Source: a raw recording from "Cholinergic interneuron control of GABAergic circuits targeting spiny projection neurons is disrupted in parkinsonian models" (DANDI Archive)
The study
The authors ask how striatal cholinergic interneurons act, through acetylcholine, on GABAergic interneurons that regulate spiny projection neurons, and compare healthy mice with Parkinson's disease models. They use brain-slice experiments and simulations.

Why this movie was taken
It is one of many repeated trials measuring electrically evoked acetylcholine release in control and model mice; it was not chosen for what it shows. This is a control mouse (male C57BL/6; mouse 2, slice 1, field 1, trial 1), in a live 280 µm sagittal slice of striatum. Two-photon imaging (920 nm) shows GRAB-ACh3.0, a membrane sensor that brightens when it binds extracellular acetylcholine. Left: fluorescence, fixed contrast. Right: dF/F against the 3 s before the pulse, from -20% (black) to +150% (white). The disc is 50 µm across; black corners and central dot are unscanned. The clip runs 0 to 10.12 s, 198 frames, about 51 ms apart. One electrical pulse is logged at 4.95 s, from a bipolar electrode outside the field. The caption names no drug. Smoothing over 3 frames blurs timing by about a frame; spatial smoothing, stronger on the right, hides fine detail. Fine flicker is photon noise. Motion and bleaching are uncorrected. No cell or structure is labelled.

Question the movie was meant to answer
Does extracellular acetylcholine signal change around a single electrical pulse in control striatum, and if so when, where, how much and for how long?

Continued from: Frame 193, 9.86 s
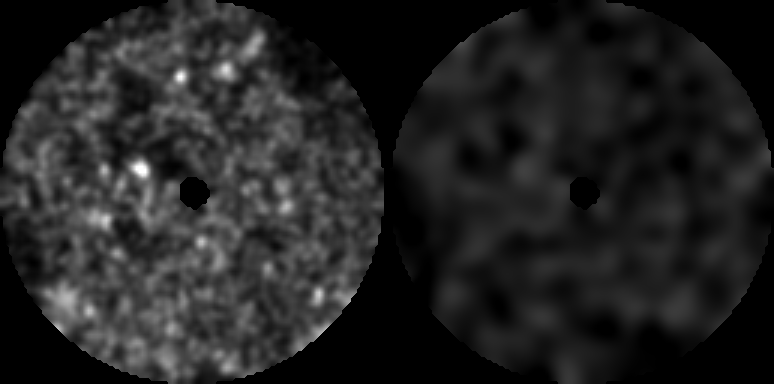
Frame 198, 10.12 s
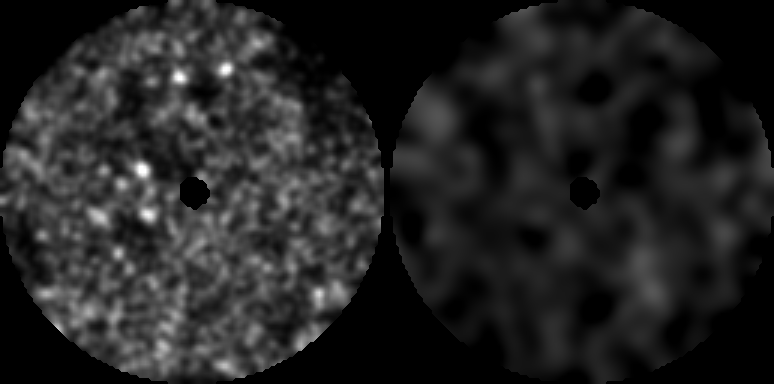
The striatal membranes end the recording reporting roughly resting acetylcholine, 5.2 s after the pulse, with no second field-wide release. A dF/F patch above the centre strengthens by 10.02 s, stretches and has mostly faded by 10.12 s, while another near the rim grows over the last three views. These views share raw frames, and the last probably averages fewer, so noise would look stronger there; a small release at the rim cannot be excluded, since its decay is not recorded. The small dF/F rise over the punctum near the centre is gone by 9.97 s though the punctum stays bright, again favouring noise or movement over acetylcholine.

In this trial, then, one pulse raised sensor-bound acetylcholine across the field to roughly 40 to 50% dF/F within 0.1 s, and it was nearly cleared in about half a second. Synchronous release from cholinergic axons and rapid hydrolysis probably explain this, but without drugs neither nicotinic recruitment of axons nor acetylcholinesterase and autoreceptor control was tested.

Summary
Striatal cholinergic interneurons release acetylcholine from dense axons, and diffusion and acetylcholinesterase clear it. GRAB-ACh3.0 reports what reaches the membranes of sensor-bearing cells. The recording opens with a field-wide slide, from about 9% above the reference to 2% by 0.8 s, then a slow decline to 1 to 3% below it before the pulse. Other control fields also start high and settle, so bleaching or light onset is likelier than falling tone. No release stands out before the pulse; local patches behave like blended photon noise.

Around the 4.95 s pulse, bound acetylcholine rose across the whole field to a mean of 45% dF/F at 5.03 s. It fell to 23% at 5.14 s, 7% at 5.34 s and 3% at 5.55 s, regaining the pre-pulse level by about 5.9 s. A synchronous axonal volley, then clearance and sensor unbinding, probably explains this course. No second field-wide release or clear rebound followed by 10.12 s. The field stayed about 3% below its reference, as continued slow bleaching would leave it, so a small undershoot cannot be tested.

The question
Yes: the acetylcholine signal rose transiently after one pulse. The first trace appears near the centre at 4.88 to 4.93 s, in views blended with post-pulse data. The mean peaks at 5.03 s, halves about 0.11 s later, and is near a tenth of its height by about 5.5 s. The rise covers the whole 50 µm field. The centre leads the outer field by about a frame, but three other control fields show the same order, so this probably reflects scan order, not a spreading front. Response size varies from place to place in a pattern that recurs in independent frames, yet release sites cannot be separated from uneven sensor. dF/F is not a concentration. Nothing comparable occurs before 4.88 s or after 5.9 s. One control trial cannot establish typical size or any disease difference.

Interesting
1. Allowing for scan order, the rise was nearly simultaneous across the field. Many axons may have been excited directly, or some recruited through nicotinic receptors. I am confident of the broad rise, not its cause. Faster line scans, with tetrodotoxin, calcium removal and nicotinic block tested separately, could distinguish these.

2. The signal halved about 0.11 s after its peak, close to the 0.12 to 0.16 s in three other control fields. I am confident of this speed, but not of how much is set by diffusion, hydrolysis or sensor unbinding. In other striatal slices, acetylcholinesterase inhibition prolongs the signal with little change in single-pulse peak [PMC13449880]. Repeating that here, with calibration by brief acetylcholine puffs, would test it.

3. A rim patch reached roughly twice the field's peak and took about twice as long to halve, then matched the field by about 5.50 s. Its excess is too large for photon noise alone, so denser release or slower local clearance is possible. Local movement and uneven sensor are not excluded, so confidence in the cause is low. Motion-corrected repeats at the same field, then with the patch recentred, would show whether it is fixed to the tissue.

4. Several of the brightest puncta hardly brightened with the pulse while the neuropil around them did. They are probably aggregates or autofluorescent material, not sensor facing released acetylcholine. Confidence is moderate. Saturating acetylcholine, then imaging in tissue without sensor, would test this.

